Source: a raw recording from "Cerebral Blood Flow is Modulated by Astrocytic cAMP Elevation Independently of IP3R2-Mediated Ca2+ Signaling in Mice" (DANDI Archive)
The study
Astrocytes wrap the brain's blood vessels. The authors ask whether raising astrocyte cAMP changes vessel diameter, and whether calcium release through the IP3 receptor type 2 is needed. A bacterial adenylyl cyclase that makes cAMP under blue light (bPAC) was expressed in mouse cortical astrocytes by AAV. Control mice, IP3R2 knockouts, startle and whisker stimulation serve as comparisons.

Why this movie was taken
It is one of many recordings of bPAC and control mice given a 25 ms blue-light pulse; it was not selected for what it shows. This is a bPAC mouse (C57BL/6J male, 10 weeks, ketamine-xylazine). Somatosensory cortex is seen from above by one-photon macroscope. A red astrocyte calcium indicator brightens as calcium rises; vessels are dark and single cells are not resolved. Left: fluorescence, fixed contrast. Right: smoothed change from the first 14 s (mid-grey none, white brighter, black dimmer; ±20%). The clip is an excerpt, 0 to 89.4 s, 150 frames about 0.6 s apart, each averaging 3 raw frames. The pulse is expected at about 14 s, but its time is not stored in the file. Blood volume, movement and uncorrected bleaching also alter brightness. Scale not recorded.

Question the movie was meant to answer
Does the astrocyte calcium signal, or the appearance of the vessels, change after the blue-light pulse, and if so when, where and in which direction?

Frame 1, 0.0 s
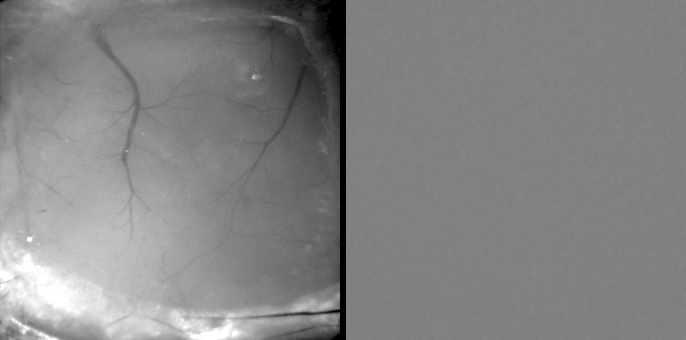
The cortical astrocytes form a continuous network whose endfeet wrap the vessels entering the somatosensory cortex, so they sit between neurons and blood supply. Their calcium indicator supplies the diffuse glow across the tissue, a sum over many astrocytes and their fine processes. Surface vessels stand out as dark branching trees because they hold no indicator and their haemoglobin absorbs light; one frame cannot securely separate arteries from veins.

In astrocytes generally, receptors coupled to Gq release stored calcium through IP3R2, while receptors coupled to Gs, such as beta-adrenergic receptors, raise cAMP. Here bPAC bypasses those receptors: blue light should make cAMP directly inside the astrocytes, testing whether cAMP alone can alter calcium or vessel tone. Contracting smooth muscle around arterioles would narrow them and expel blood; relaxation would do the opposite.

At this moment, before the expected pulse, the astrocytes are near their baseline calcium: the change map is almost uniformly neutral, with no local hotspot or travelling wave, and no vessel outline appears in it. Ketamine-xylazine probably contributes to this quiet, since anaesthesia suppresses astrocyte calcium activity in other work. Uneven brightness across the cortex probably reflects expression, illumination and the window, so it cannot be read as regional differences in calcium.

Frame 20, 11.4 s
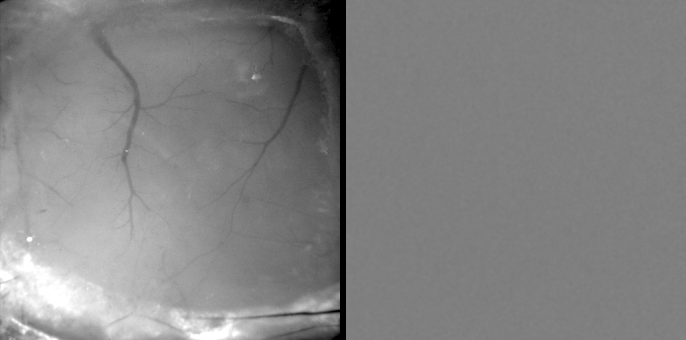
The astrocyte network stays at rest through these 11 s, with no calcium rise shared by enough cells to show at this scale. The change map shows no hotspot or wave. Because the reference is the average of this same period, the earlier neutral map showed only that calcium was close to that average; its near-steadiness over time is the better evidence of rest. The one trend is a very slow, uniform dimming of about 0.03% per second, too even and gradual for an astrocyte event and probably bleaching or a slow drift in light or blood volume. Small calcium events in single astrocytes or endfeet could still be occurring, lost in the summed light.

The vessels also hold their tone: the dark trees keep their outlines, and no paired edges appear along them in the map. Slow vasomotion, which in other work cycles roughly every 10 s, is therefore absent or too small to see here. This steadiness means that a clear change after the expected pulse would stand out from spontaneous activity, although timing alone would not prove that cAMP caused it.

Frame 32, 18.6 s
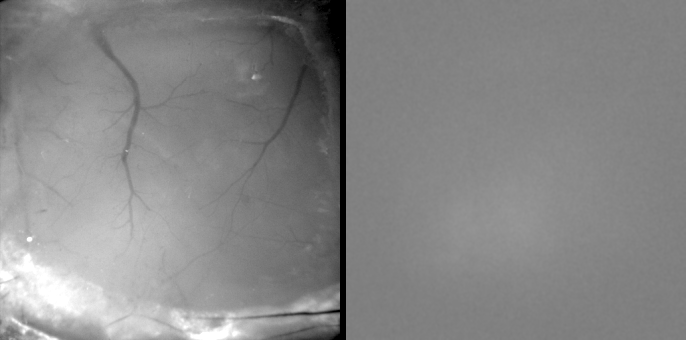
The astrocytes have begun to leave rest: a broad patch of cortex around the terminal branches of one large vessel tree is brightening, probably because calcium is rising in many astrocytes together. The tissue was still neutral at 15.0 and 16.2 s, faintly brighter at 17.4 s and clearly so by 18.6 s, though only by a few percent, with a weaker rise reaching toward the neighbouring tree.

If the pulse came at about 14 s, the lag is roughly 3 s. An instantaneous light artefact would not behave this way, whereas bPAC building up cAMP, followed by slower calcium release or entry, could. The patch probably reflects where blue light and bPAC expression were strongest; its soft, graded edge does not yet show a wave passing from cell to cell.

The vessels show no clear calibre change. Less blood in unresolved microvessels could also brighten the tissue, so calcium is favoured but not proven; bleaching would dim it.

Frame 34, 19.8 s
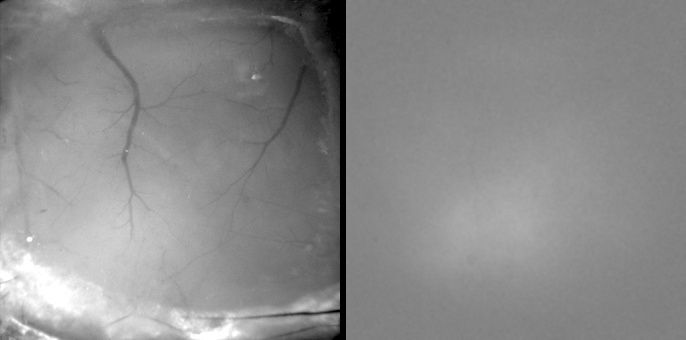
Astrocyte calcium is probably climbing quickly across the same patch, since its brightening roughly doubles in 1.2 s to perhaps 5-6% above baseline. The centre stays around the terminal branches of the large vessel tree while the surrounding cortex brightens more weakly, mostly toward the neighbouring tree. The patch looks larger mainly because its dim margins are becoming detectable. This fits many astrocytes responding together, most strongly at the centre, better than a wave passing from cell to cell, although slower recruitment through gap junctions or released ATP could contribute at the edges.

The lower trunk of the large vessel is now faintly visible as a line that brightens less than the tissue beside it. That is expected if the signal comes from astrocytes, because blood carries no indicator. Slight widening could look similar, but the vessel's outline shows no measurable change. The still-accelerating rise, well after the expected pulse, suggests a process amplified inside the cells, though whether it uses IP3R2 stores cannot be told here.

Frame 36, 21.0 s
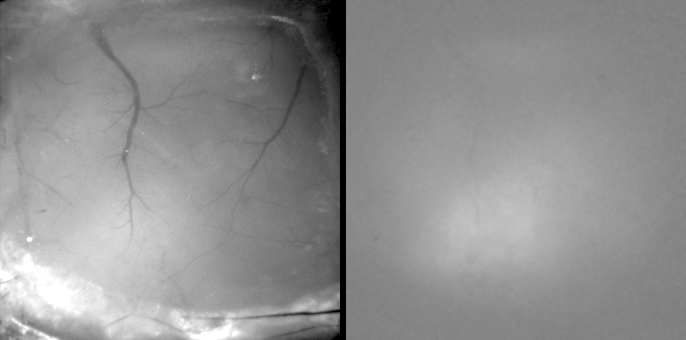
The astrocytes are probably still raising their calcium together: around the terminal branches of the large vessel tree, brightening has grown from about 6% to roughly 9-10% above baseline, with no plateau yet. The gain in this interval is similar to the last, so the rise now looks steady rather than accelerating. Calcium release or entry therefore still outpaces removal by pumps, perhaps because cAMP made during the brief pulse outlasts the light.

More distant astrocytes seem to be joining weakly, since a faint rise now covers much of the cortex and remains strongest toward the neighbouring tree. The centre stays in place and no bright front separates from it, which still favours a graded, shared response. Light scattered from the centre could exaggerate this spread.

The large vessel's trunk shows along more of its length as a thin line lagging the surrounding tissue, as expected for blood without indicator. Its outline shows no clear widening or narrowing, so vessel tone has not measurably followed the calcium signal.

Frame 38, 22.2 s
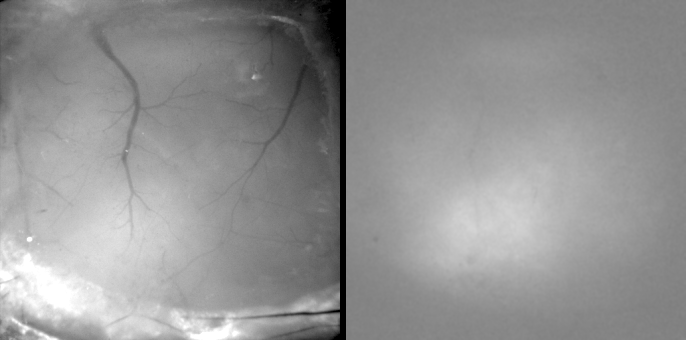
The astrocytes are probably still adding calcium, but the rise at the centre may be starting to slow: it has gone from roughly 9-10% to about 12% above baseline, a slightly smaller step than the last. A slowdown would be expected as stores empty, release channels close or pumps speed up, though two short intervals cannot establish it, and there is no peak yet.

The surrounding cortex is gaining too, on both sides of the large vessel's trunk and toward the neighbouring tree. Because centre and surround climb together, with no band of brightening moving outward, more distant astrocytes are probably responding to weaker stimulation, with coupling between cells or scattered light adding to the reach. The patch ends more abruptly toward the nearby window edge, perhaps a limit of illumination or expression rather than of signalling.

The vessels keep their outlines. The trunk's faint line still fits blood without indicator, so no dilation or constriction is evident about 8 s after the expected pulse.

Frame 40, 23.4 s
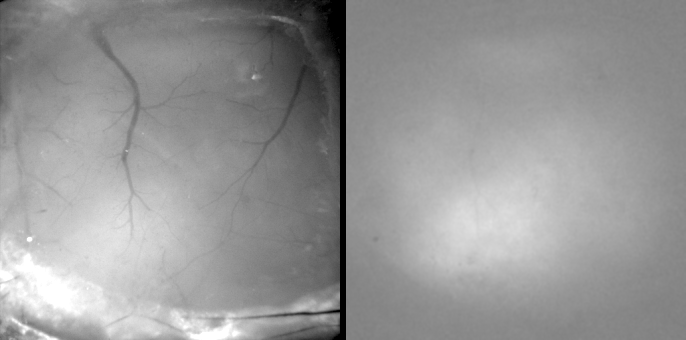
The astrocytes are probably still gaining calcium, but more slowly: brightening at the centre goes from about 12% to roughly 14% above baseline, the second interval running with a smaller step. That supports the slowing suspected earlier. Release or entry still exceeds removal, but the margin is narrowing, perhaps as stores run down or pumps speed up. Indicator saturation could also flatten the curve, although its range here is unknown.

The surrounding cortex continues to brighten on both sides of the large vessel and toward the neighbouring tree, while the centre stays in place. Weakly stimulated astrocytes thus appear to be following the same rise at lower amplitude, with still no moving front.

The large vessel's terminal branch now stands out within the brightest tissue as a thin line that lags it. Growing contrast with blood can explain this. The trunk's width is unchanged to within about 1%, so no dilation is evident there about 9 s after the expected pulse. Along the thin terminal branch the dark line looks 2-3% broader, which could be slight dilation or simply poorly lit indicator beside the vessel; its side branch shows no such change.

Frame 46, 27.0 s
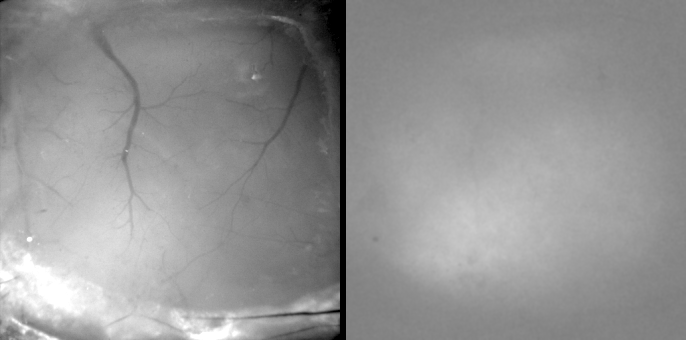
The astrocytes have passed their calcium peak and are probably now clearing calcium faster than they release or admit it. Brightening around the large vessel's terminal branches tops out near 14% at about 23.4-24.0 s, then falls steadily to roughly 10% by 27.0 s. The earlier slowing was therefore the approach to a peak, and lasting indicator saturation becomes less likely. Pumps returning calcium to stores or out of the cell, with release channels closing, could produce this decline; whether cAMP is falling too cannot be seen.

The decay is uneven. Astrocytes toward the neighbouring tree peak about 0.6 s after the centre and by 27.0 s have lost about 13% of their smaller rise, against 22% at the centre. More weakly stimulated cells may respond with a slightly later, slower transient, or coupling may sustain them, but no bright front moves outward.

Growing blood volume could also dim the tissue through haemoglobin absorption, so some of the fall may be vascular. The surface trunk shows no measurable calibre change, although smaller vessels are unresolved.

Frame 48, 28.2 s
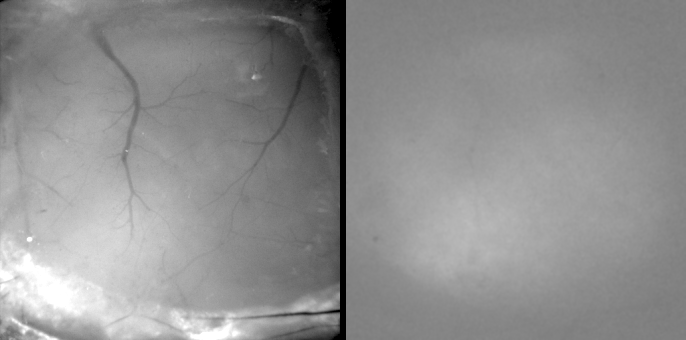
The astrocytes are probably continuing to clear calcium, and the decline is now steep well beyond the centre. Around the large vessel's terminal branches, brightening falls from about 10% to roughly 8% above baseline in 1.2 s, while the weaker rise toward the neighbouring tree, which had been falling only slowly, now drops more than twice as fast as in the interval before. The more distant cells therefore follow the same course slightly later, which leaves little need for coupling to sustain them.

The centre still loses most in absolute terms, so the cortex is becoming more even. That is expected if pumps remove calcium faster where more has accumulated, and no bright front moves outward as the centre fades.

The large vessel's trunk and terminal branch remain faintly darker than the tissue in the change map. If blood's lack of indicator were the only cause, these lines should fade as the tissue returns to baseline; if they persist or darken, slight dilation becomes more plausible. The trunk outline shows no measurable change yet.

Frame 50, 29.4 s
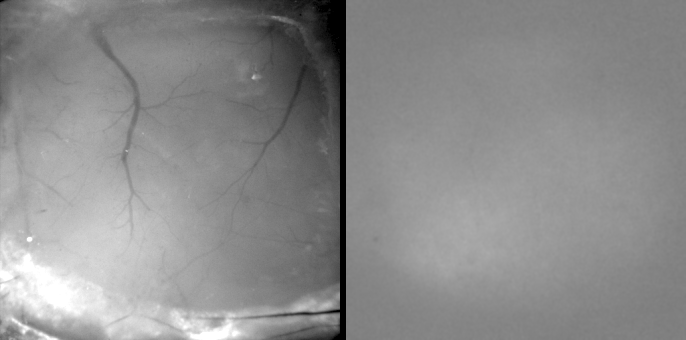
The astrocytes are probably still returning calcium to stores or pumping it out. Brightening around the large vessel's terminal branches drops from about 8% to roughly 5-6% above baseline, and the surrounding cortex fades with it. The centre has now lost just over half its peak in about 5.5 s, a slower change than the rise, most of which took place within about 5 s. Removal is thus outpacing release by less than release had outpaced removal. The pumps have not yet restored rest: a low, broad elevation still extends toward the neighbouring tree, at a little over half the strength of the centre.

The vessel lines offer a first answer to the question of dilation. The large vessel's trunk and terminal branch are fading with the tissue, leaving only faint traces, as expected for blood without indicator. They fade slightly more slowly than the tissue, leaving roughly 1% more vessel contrast than its brightness predicts. That could hint at dilation of about 1%, or at uneven calcium decay beside the vessel; the trunk's width shows no change to support it about 15 s after the expected pulse.

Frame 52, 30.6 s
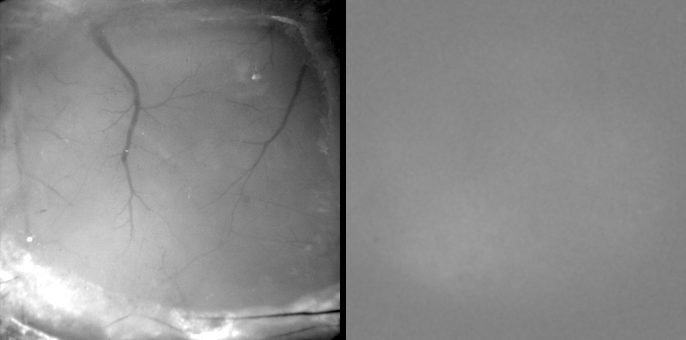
The astrocytes are probably close to restoring resting calcium: brightening around the large vessel's terminal branches falls from about 5-6% to roughly 3-4% above baseline, and the weaker rise toward the neighbouring tree fades with it. The drop seems slightly smaller than the last, as expected when pumps have less excess calcium to remove, though one short interval cannot establish a slowing. The centre is still almost twice as elevated as the cortex toward the neighbouring tree, although the difference is now less than 2%. No second rise appears, so any cAMP still present is not sustaining high calcium.

The large vessel's trunk and terminal branch have almost merged with the tissue in the change map, continuing the fade expected of blood without indicator. This further weakens the case for lasting dilation of the large vessel, whose outline is unchanged. Whether the signal settles at baseline or falls below it matters next: an undershoot could reflect greater blood volume, bleaching or calcium below its starting level.

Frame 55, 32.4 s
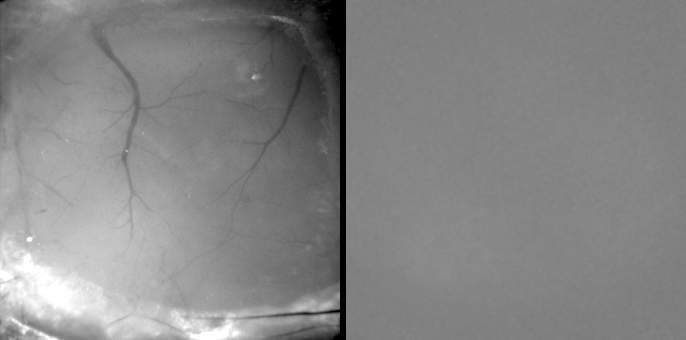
The astrocytes have brought calcium nearly back to rest: brightening around the large vessel's terminal branches falls from about 3-4% to roughly 1% above baseline, and most of the cortex is now neutral. A barely detectable remnant persists beyond those branches, toward the nearby window edge, within the area that responded strongly. The drop per second is somewhat smaller than during the steep fall, supporting the suspected slowing as pumps run out of excess calcium to remove. The shared response therefore lasted about 15 s, rising over roughly 6 s and falling over about 9 s, as a single transient so far.

The large vessel's trunk and terminal branch no longer stand out clearly in the change map, and its outline is unchanged. Their disappearance along with the tissue signal fits blood without indicator and leaves little sign of lasting dilation or constriction here. No undershoot has appeared, but the signal is still falling slightly, so whether it stops at baseline remains open.

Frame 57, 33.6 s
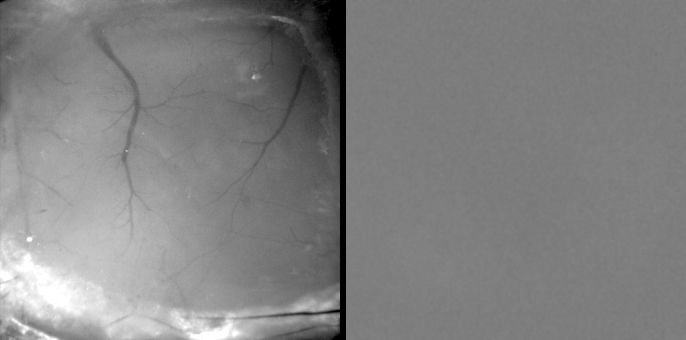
The astrocytes have probably brought their shared calcium back to the resting level. The last trace of brightening, beyond the large vessel's terminal branches toward the nearby window edge, fades through 33.0 s and is gone by 33.6 s, leaving the whole cortex close to its starting brightness and to the slightly lower level it had just before the response. About 20 s after the expected pulse, any cAMP that remains is not holding calcium measurably high, though cAMP itself is not reported here.

The signal has not settled, however. It crosses baseline while still falling by about 1.2% per second at the centre, only slightly more slowly than before, so release and removal, or whatever else sets the brightness, are not yet in balance and an undershoot is likely. Parts of the cortex between the two vessel trees already look very slightly dim, by about half a percent. Neither vessel tree shows in the change map or changes its outline, so the surface vessels seem to hold their tone as the calcium transient ends.

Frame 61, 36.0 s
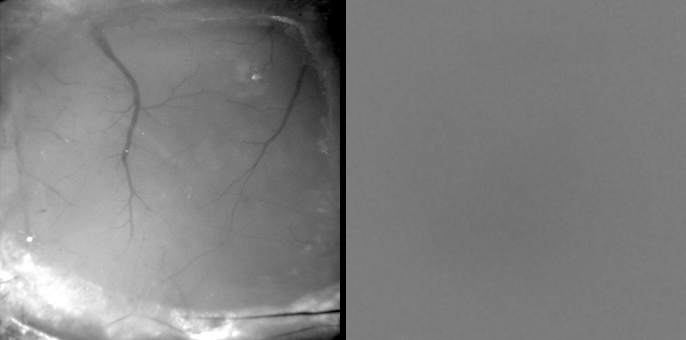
The cortex has now slipped slightly below its starting brightness, so the response did not simply stop at rest. The signal keeps falling through 34.8 and 35.4 s, and by 36.0 s a broad, soft-edged area is roughly 1-2% below baseline, lowest beside the large vessel's terminal branches and toward the neighbouring tree. The faint dimness between the trees at 33.6 s was probably the start of this undershoot.

Two processes could produce it. Pumps may have carried astrocyte calcium below its resting level, or local small vessels may be holding more blood, whose haemoglobin absorbs light. Part of it is probably neither: the cortex was already dimming slowly before the response, and control mice of this study, which show no calcium rise, have dimmed by about 1% at the same time, also most toward the middle of the window. What sets this dimming apart is its speed, about 0.6% per second against a few hundredths in the controls.

Neither vessel tree stands out in the map or changes outline, so any added blood would have to lie mainly in unresolved vessels.

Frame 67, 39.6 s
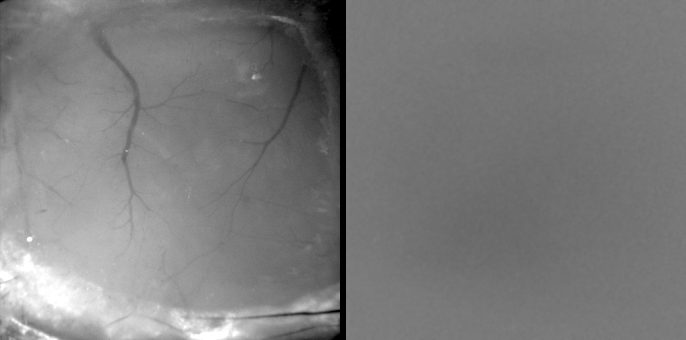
The cortex is sinking further below its starting brightness, slowly and without recovery. The dimming grows from roughly 1-2% to almost 3% by 39.6 s, and its deepest part now lies beside the large vessel's terminal branches, where astrocyte calcium rose most. The match in place is close, but it is weak evidence of cause, because tissue rich in indicator would show both the largest calcium signal and the most bleaching.

The pace is more informative: about 1% is lost in 3.6 s, several times slower than the calcium decline yet nearly ten times faster than the drift in control mice of this study, which have dimmed by only 1-1.4% by now. A separate, slower process may therefore follow the response, such as small vessels filling with blood, or astrocytes holding calcium below rest because stores are refilling or cAMP is altering its handling.

The surface vessels keep their outlines and do not appear in the map. This cannot decide between blood and calcium, since even during the rise the trunk became visible only at about 5-6%.

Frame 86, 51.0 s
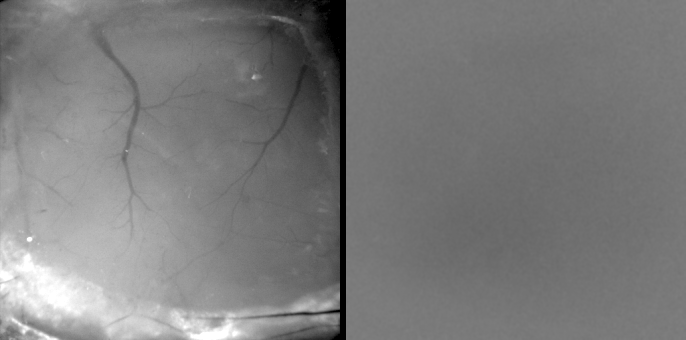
The cortex has settled into a shallow undershoot. Its deepest part, beside the large vessel's terminal branches, stays roughly 3-3.5% below starting brightness from about 43 s to 51.0 s, with changes no larger than the differences between neighbouring frames. The earlier sinking has therefore stopped without yet turning into visible recovery.

Whatever lowers the signal now appears close to balance. Astrocytes could be holding calcium slightly below rest while release stays suppressed or stores refill, or small vessels could be holding extra blood at a new, steady tone. Control mice of this study keep dimming slowly and have reached only 1-2% by now, so bleaching or drift explains part of the loss but neither its depth nor its levelling. If the same drift continues here, a level signal may hide a slow recovery.

No second calcium rise appears about 37 s after the expected pulse, so the response remains a single transient. The trunks keep their width to within about 1%, giving no sign of delayed dilation or constriction there.

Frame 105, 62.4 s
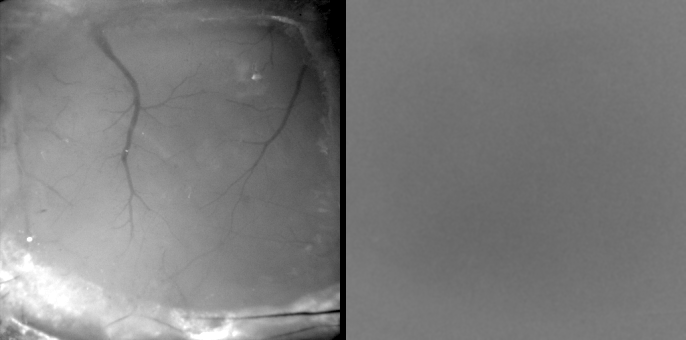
The undershoot persists without returning to the starting level, and the cortex does not dim further. The area beside the large vessel's terminal branches lies roughly 3.2% below its start, a few tenths of a percent less than ten to fifteen seconds ago, so the low point has eased slightly. The cortex toward and between the two vessel trees looks a little dimmer at 62.4 s, but brightness dips and returns within a second or two, so this is a flicker and not a widespread change.

The steady level is itself informative. In control mice of this study the same region goes on dimming slowly, from about 1-2% to roughly 2-2.5% over this interval. If the same drift acts here, something is lifting the signal against it: astrocyte calcium may be returning toward rest, or small vessels may be losing their extra blood. Neither can be told from the other.

No second calcium rise appears about 48 s after the expected pulse, and the surface vessels keep their outlines.

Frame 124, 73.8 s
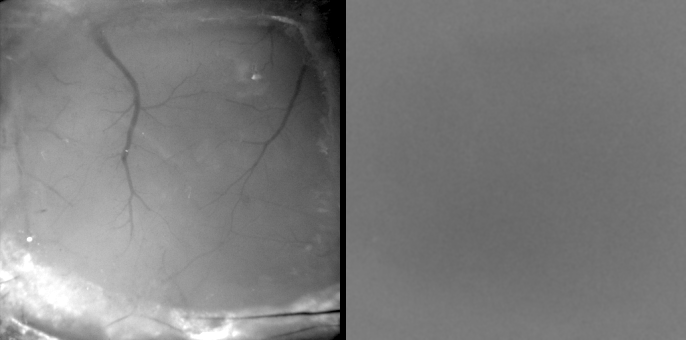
The cortex stays in its shallow undershoot, with at most a hint of easing. Between the two vessel trees and beside the large vessel's terminal branches it may be a tenth or so of a percent brighter at 73.8 s than at 62.4 s, but that is about the size of the differences between neighbouring frames, so I do not count it as recovery. The terminal-branch area remains slightly the dimmest, roughly 3% below its start.

In control mice of this study, slow dimming without any calcium rise has by now brought the same region to about 2-3% below its start. The dimness here is therefore no longer clearly deeper than ordinary drift. The simplest reading is that the extra loss that followed the calcium transient, whether from blood or from calcium below rest, has partly recovered while bleaching or drift took its place.

The astrocytes show no second shared calcium rise about 60 s after the expected pulse, and the surface vessels keep their outlines.

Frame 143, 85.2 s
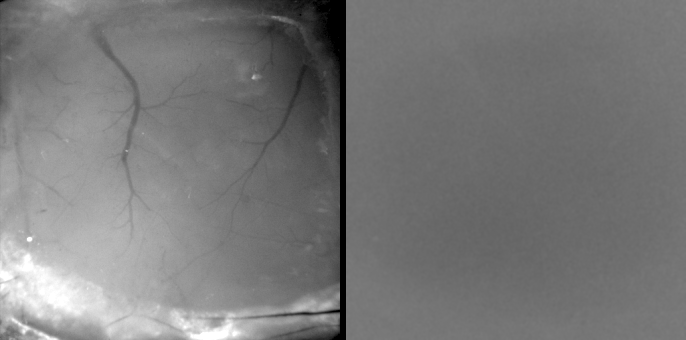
The astrocytes show no new response: the change in this interval is a small, abrupt dimming of the whole field, by about 0.6% within roughly a second around 77-78 s, after which the level holds to 85.2 s. Astrocyte calcium is an unlikely cause, because the step is nearly equal everywhere, including the window rim that barely took part in the calcium rise. Bleaching would be gradual and would favour tissue rich in indicator. A small drop in illumination fits best. The area beside the large vessel's terminal branches is still the lowest, now roughly 3.5% below its start.

Control mice of this study have dimmed by about 3% in the same region by this time, so little of the remaining dimness can be assigned to the response. About 71 s after the expected pulse, the astrocytes have shown one shared calcium transient and no second rise. The large vessels keep their outlines, so any lasting change in vascular tone is either too small to measure or confined to unresolved vessels.

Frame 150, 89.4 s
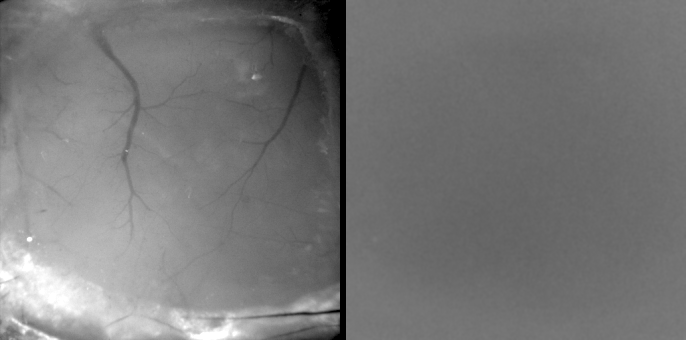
The cortex does not visibly change over these last 4 s: it stays dim, lowest beside the large vessel's terminal branches at roughly 3.5% below its start, with only small ups and downs between frames. The excerpt ends, about 75 s after the expected pulse, without a return to the starting brightness.

Taken together, the astrocytes probably raised calcium once, over about 15 s and most strongly around those branches, then stopped. A faster dimming followed, beyond what control mice of this study show, but by the end their cortex has dimmed by about as much. The late level is therefore probably mostly bleaching or drift, and calcium below rest or extra blood in small vessels is needed only for the first few tens of seconds after the transient. A measure of blood volume that does not depend on the calcium indicator would help separate them.

The surface vessels keep their outlines to the end. The trunks' apparent width stays within about 1%, which makes calibre changes above roughly 3% unlikely there; thinner branches and unresolved vessels are less constrained.

